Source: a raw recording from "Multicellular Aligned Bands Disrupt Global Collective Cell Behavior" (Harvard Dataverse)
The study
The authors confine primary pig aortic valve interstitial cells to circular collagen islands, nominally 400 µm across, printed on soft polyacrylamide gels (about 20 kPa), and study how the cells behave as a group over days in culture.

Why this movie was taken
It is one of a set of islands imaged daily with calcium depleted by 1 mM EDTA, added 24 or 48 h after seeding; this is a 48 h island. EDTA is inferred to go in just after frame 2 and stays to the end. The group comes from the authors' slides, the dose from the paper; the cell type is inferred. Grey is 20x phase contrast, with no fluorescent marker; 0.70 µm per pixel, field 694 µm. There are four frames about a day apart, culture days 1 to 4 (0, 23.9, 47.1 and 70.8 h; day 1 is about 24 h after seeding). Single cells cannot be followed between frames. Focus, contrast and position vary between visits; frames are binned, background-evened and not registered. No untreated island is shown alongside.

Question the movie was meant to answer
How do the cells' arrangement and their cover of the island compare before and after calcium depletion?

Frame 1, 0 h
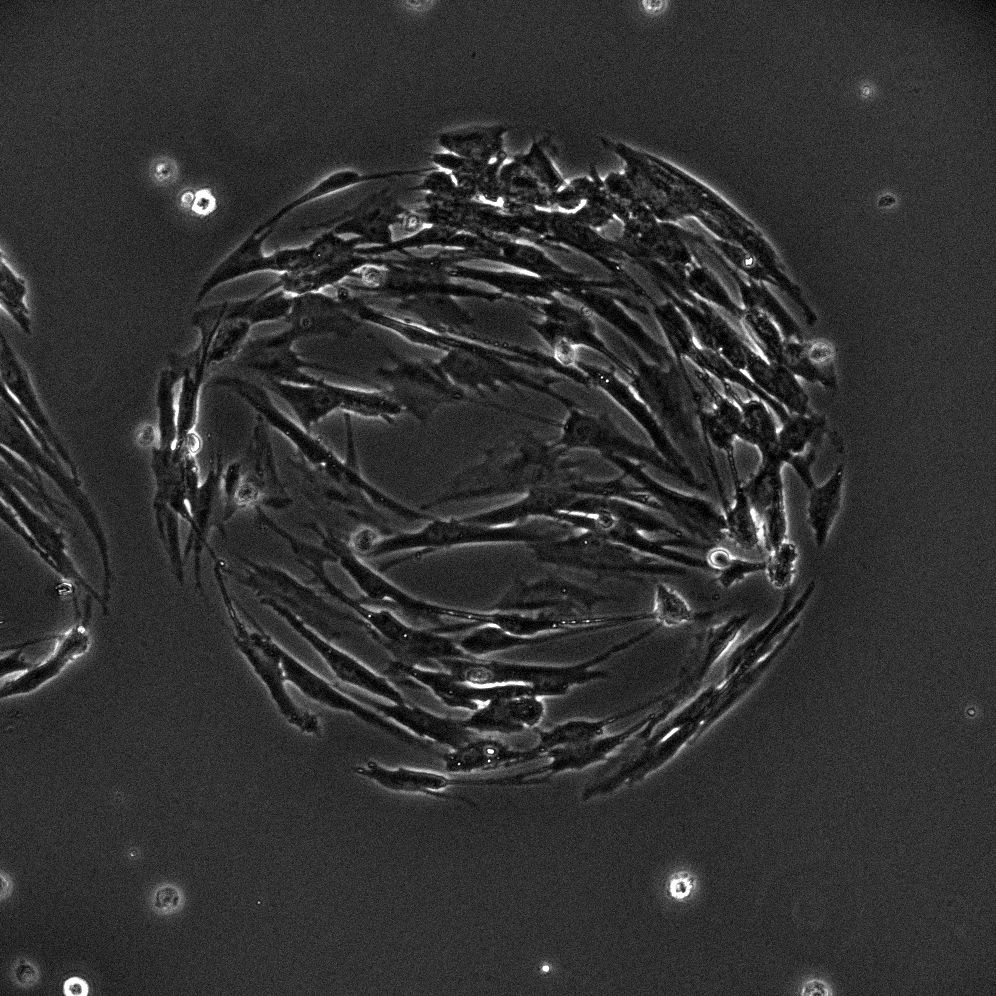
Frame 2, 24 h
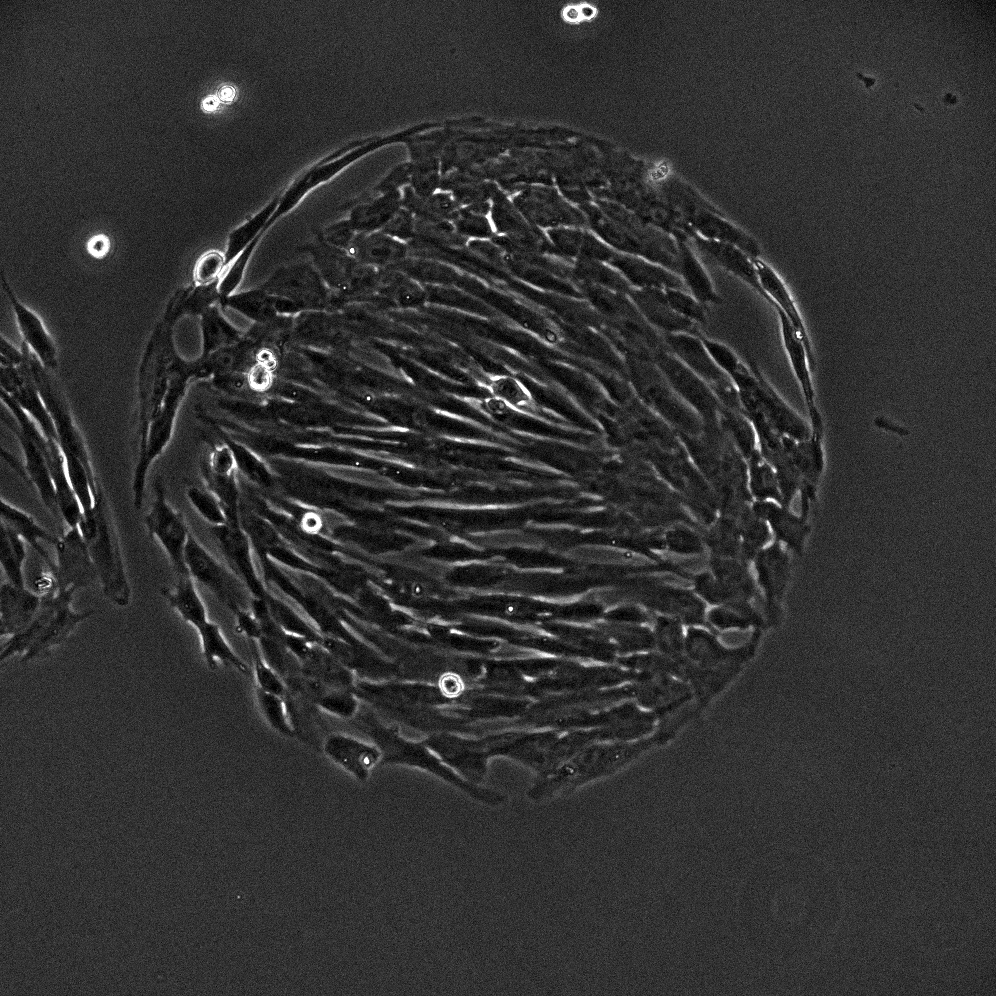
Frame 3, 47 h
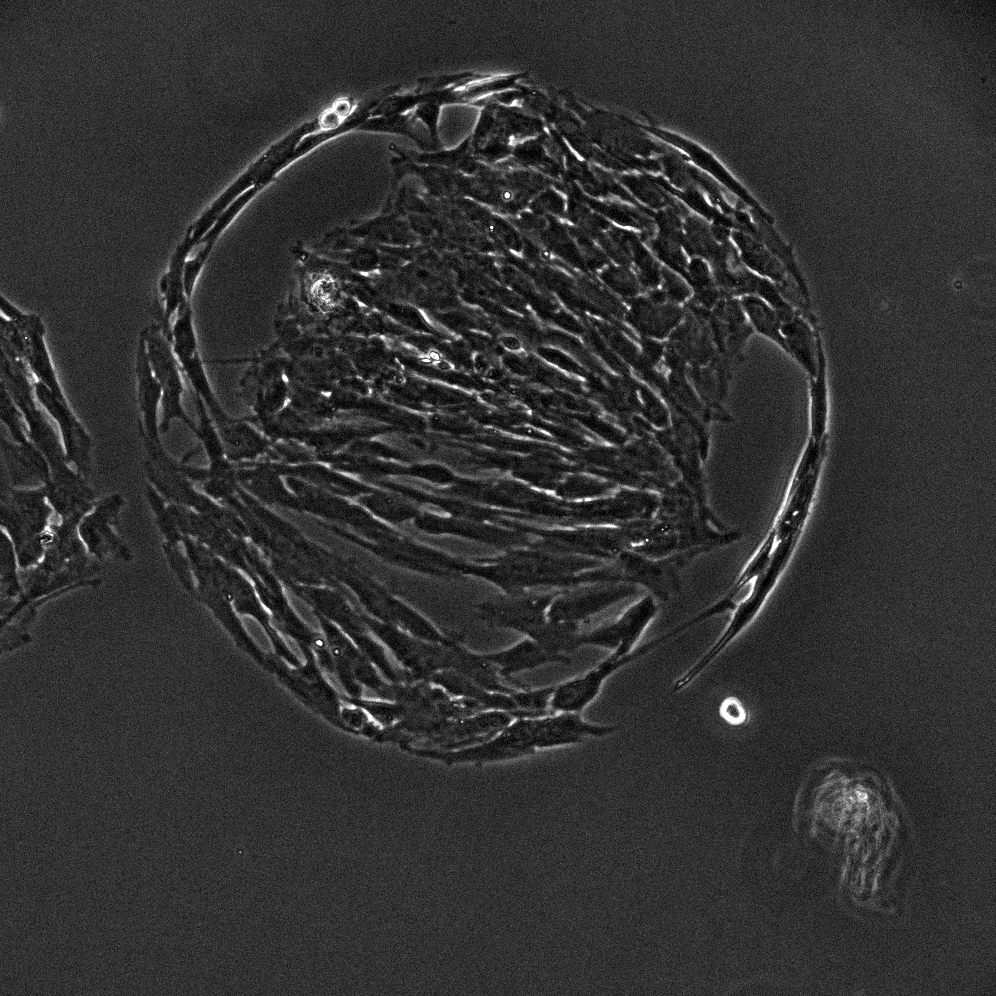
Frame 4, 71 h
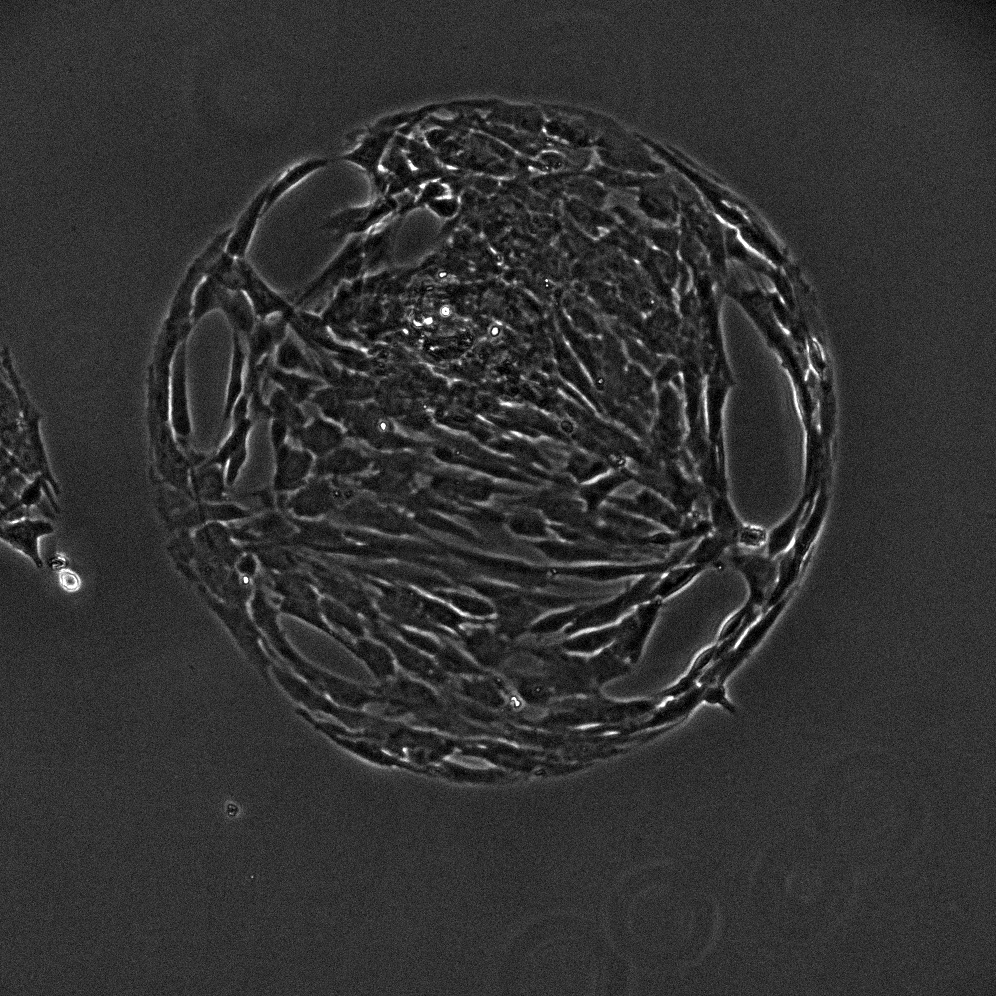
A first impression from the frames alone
Alignment is lost in the half of the band that lost its end anchorage and kept in the half still anchored. Seen: at 47 h many upper-interior spindles end at free sheet edges, at the upper-left gap on one side and the right-flank gap on the other, while lower spindles still run into rim tissue on at least the left side. A day later the upper interior is short-celled and polygonal, including broad, clearly outlined cells just inside the bridged left gap where slender spindles lay at 24 to 47 h. The lower interior is still aligned. Inference: alignment may need tension along the cells' long axis with both ends held, and losing an end would unload the cells and let them shorten. This would tie the gaps and the loss of order into one mechanical sequence without a direct EDTA effect on cell shape. Caveat: the top was already polygonal at 24 h and less uniform at 47 h, so order may have weakened first.

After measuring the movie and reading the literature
Upper cells lose alignment; gap link not upheld
In one island of heart-valve cells given a calcium-binding chemical, the upper half lost its parallel order while the lower half mostly kept it, but two sister islands lost order with no gap detected and three kept or gained order despite gaps, so losing an end attachment is not shown to be the cause.

What cannot be tested comes first: no untreated island, no hourly frames, no cutting or force data. The tests that could be run went mostly against the anchorage idea, and one went against my own alternative.

Seen in this one island: a band of spindles crosses the disc at 24 h, with upper and lower halves equally ordered (0.62, 0.66) though a cap at the top is already polygonal. At 47 h large gaps have opened and upper order is 0.47 against 0.63; at 71 h 0.43 against 0.59. The difference survives 8 settings, contrast checks and removal of the debris heap. The first reader's asymmetry is real. The timing is not as described, since most loss is present when the gaps are first seen, and the lower half was not anchored: 401 of 421 lower points trace to a gap at one or both ends.

Is lost anchorage the cause? In favour, tracts with both ends at gaps fell more from 24 to 47 h (0.17) than tracts with one end there (0.07), in both halves. Against, both-gap tracts then stopped falling while one-gap tracts fell; the few tracts without a gap end fell most; and the halves differ within the same end class. In sister islands the link failed in 5 of 5. Two lost order on day 4 with no interior gap detected on day 3 (B1_ROI2, B1_ROI9). A2_ROI15 kept order in both-gap tracts (0.66 to 0.68). Two EDTA-from-24 h islands, with 36 and 44% bare area, had order 0.70 and 0.73 and slender cells, though they are too sparse to speak for cohesive sheets.

I favour, at about 45%, a patchy spindle-to-compact change that does not need lost ends, resembling that in printed discs of rat fibroblasts (PMC8478414). This is inference. Its cause is untested: I expected crowding, but boundary length per area is equal in the two halves and nearly constant, and texture width does not change, so crowding is not supported. A direct EDTA effect, or shape change opening the gaps, remains possible at about 15% each, as does the first reader's idea.

The images are single exposures without projection or averaging; daily sampling and unregistered frames limit timing and same-place comparison, not the within-frame difference. The source paper could not be read. What is left as new is a one-island description, so interest is low.

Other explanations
1. Lost end anchorage unloads cells (first reader), about 15%. Seen for: at 47 h both-ends-at-gap tracts 0.49 (0.43 to 0.55) v one-end 0.60 (0.56 to 0.64), from 0.66 and 0.68 at 24 h, so the fall from 24 to 47 h is larger in the both-gap class (0.17 v 0.07); same sign in the upper half (0.43 v 0.53; 0.20 v 0.14 fall) and lower half (0.57 v 0.66; 0.12 v 0.03 fall); upper order rises with distance from a gap at 47 h, 0.38 to 0.62. Seen against: later change is opposite (both-gap 0.486 to 0.491, one-gap 0.603 to 0.522); tracts with no gap end fell most, 0.81 to 0.48, upper 0.78 to 0.34 (only 53 and 33 points in few blocks); at 71 h upper order is lowest away from gaps; A2_ROI15 tracts with both ends at gaps on day 3 stay ordered, 0.66 to 0.68 (123 points); EDTA24h islands with 36 and 44% bare area have order 0.70 and 0.73 and interior objects with median aspect ratio 3.8 (n=13) and 6.9 (n=20), rough segmentation. Those islands are sparse, so they test single cells, not cohesive tracts.
2. Shape change first, gaps second: about 15%. Top row polygonal at 24 h beside small gaps; daily frames cannot time it.
3. Direct EDTA effect: about 15%. Needs an untreated island. Against: EDTA from 24 h gives slender aligned cells.
4. Crowding or overgrowth as sole cause: about 5% after the boundary-density result.
5. Artefact as the whole cause: about 5%. See focus, contrast and heap checks.

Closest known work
Nearest that I opened: PMC8478414: rat embryonic fibroblasts in 344 um printed discs turn from spindle to compact between 24 and 48 h; EGTA abolishes radial alignment and leaves boundary cells circumferential. Same: disc confinement, spindle-to-compact change, calcium chelation. Differs: cell type, rigid substrate, no gaps or end test. Left as new: only that in one valve-cell island the change is confined mostly to one half.
PMC8079399 (opened): MC3T3-E1 cells align along the axis in which a collagen matrix is fixed, needing myosin tension. Same: alignment follows fixed ends. Differs: alignment is built in a deformable matrix, not lost on release.
PMC10334361 (source, not readable). PMC10019763 (abstract only): crisscross second layers of myoblasts; a lead for the piled region.

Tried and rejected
Tests the claim needs: (1) order by end class: run, mixed. (2) Does end class predict later loss: run, came out against. (3) Repeat in other islands: run, 0 of 5. (4) Untreated islands, hourly timing, end cutting, traction: cannot be run here. (5) Crowding for my own reading: run by proxy, came out against; a cell count was not possible.
My first end-class tracing took slivers under the outline for gaps; rerun without them gave much the same values. The automated outline merged the neighbour island and was replaced by circle fits. Raw-data handling: each frame is a single phase image, with no projection or time averaging; 2x2 binning and background division act alike on both halves; one fixed contrast; frames unregistered, so I aligned them by island centre only, without rotation, and same-position comparisons are approximate. Excerpting to one frame a day does limit the timing. Focus differs between visits, but the comparison is within each frame.

